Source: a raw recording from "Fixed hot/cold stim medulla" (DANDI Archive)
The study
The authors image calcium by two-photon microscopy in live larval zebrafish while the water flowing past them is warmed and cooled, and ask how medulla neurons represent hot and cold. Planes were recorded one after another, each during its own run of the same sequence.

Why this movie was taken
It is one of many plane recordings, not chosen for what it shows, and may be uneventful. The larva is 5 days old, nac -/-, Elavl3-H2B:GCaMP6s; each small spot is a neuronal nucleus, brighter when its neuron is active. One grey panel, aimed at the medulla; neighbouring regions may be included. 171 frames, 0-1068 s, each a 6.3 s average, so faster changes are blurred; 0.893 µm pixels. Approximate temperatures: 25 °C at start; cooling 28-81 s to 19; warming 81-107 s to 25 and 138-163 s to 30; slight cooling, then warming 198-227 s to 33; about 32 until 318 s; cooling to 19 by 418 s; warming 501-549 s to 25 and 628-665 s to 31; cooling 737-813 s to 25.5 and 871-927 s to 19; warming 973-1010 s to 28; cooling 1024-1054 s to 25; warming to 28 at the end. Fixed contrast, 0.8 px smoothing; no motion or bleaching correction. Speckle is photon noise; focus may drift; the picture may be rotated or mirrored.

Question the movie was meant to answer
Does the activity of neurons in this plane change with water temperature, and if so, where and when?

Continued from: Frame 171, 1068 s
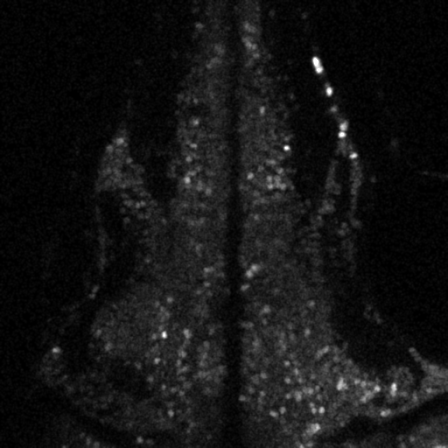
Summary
Other work shows that temperature-sensing afferents, including trigeminal neurons, drive hindbrain circuits that adjust swimming. Here, spiking brightens nuclear GCaMP6s, which decays in about 4 s (PMC8154985), so 6.3 s frames report sustained drive and bursts.

Cooling recruited selected neurons at 28-81, 318-418, 737-813 and 871-927 s. A lateral mid-hindbrain pair brightened in all four and faded once cooling stopped. Posterior lateral and anterior groups could stay active at 19 °C, past 80 s in the first hold (to 503-515 s) and to about 980 s in the second, so transient and sustained cold drive probably coexist.

Heating was followed by a broad burst at 170 s, just after the ramp ended, then by raised activity from 207 s that pulsed roughly every 12-20 s and sank by 302 s at steady heat. Similar bursts came at 346 s during early cooling, at 597-603 and 622-628 s near 25 °C, and at 704 s, probably with swimming or arousal. Warming from cold dimmed cold-sustained cells by 993 s while dense anterior neurons brightened; these had mostly quieted by 1024 s.

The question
Yes for cooling, less surely for heat. Of 342 nuclei followed, 17 tracked the rate of cooling closely (r above 0.6), against at most one when the temperature record was shifted in time; none tracked the rate of warming. The changes produced at 60-80 and 905-925 s resemble each other (r 0.74), in the anterior groups, beside the midline and in the posterior lateral groups. Three other planes of this fish also brightened during these two coolings. Sustained cold activity at 459-515 and 949-974 s is modest: the posterior groups were about 15% brighter at 465-500 s than at 10-27 s, when the same nuclei were in view. It fades on warming at 515-553 and 980-993 s.

Heat raises activity at 207-302 s and again at 697-767 s, and 107 nuclei follow temperature above 26 °C. But the plane drifts over the same minutes, the pattern partly overlaps that of the 603 and 622 s bursts, and such bursts can occur without heat, so this may be motor or arousal activity rather than a heat code. Swimming was not recorded. Absolute temperature, rate and adaptation remain incompletely separated.

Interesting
1. The mid-hindbrain pair behaves like a detector of falling temperature. It begins to rise about 15-35 s into each of four coolings, with the water at roughly 30, 29, 23 and 22 °C, and fades within about 35 s of each ramp ending. It ignores steady cold, and also the short final cooling from 28 to 25 °C, so it probably needs accumulated fall. Confidence is moderate to high, though it is only two cells. Ramps of varied rate, length and end temperature would test this.

2. Hindbrain-wide bursts favour warm water: of 13 counted, eleven came at about 28 °C or above, two near 25 °C and none below 24 °C. Freely swimming larvae likewise swim less often at 18 than at 26 °C (PMC8456632), so temperature may act partly through arousal or motor drive. Confidence is moderate. Tail or motor-nerve recording would test it.

3. The brain slides by about 2-4 µm along the body axis with each warming and drifts back afterwards, and does so in the other planes of this fish too. This slow movement follows temperature, so it is probably mechanical rather than caused by swimming; briefer plane changes accompany the strongest bursts. It makes cells that switch during warming, including the dense anterior cells at 993-999 s, the least secure. Confidence in the movement is high, in what it hides low. Volumetric imaging with a calcium-independent nuclear marker would separate the two.

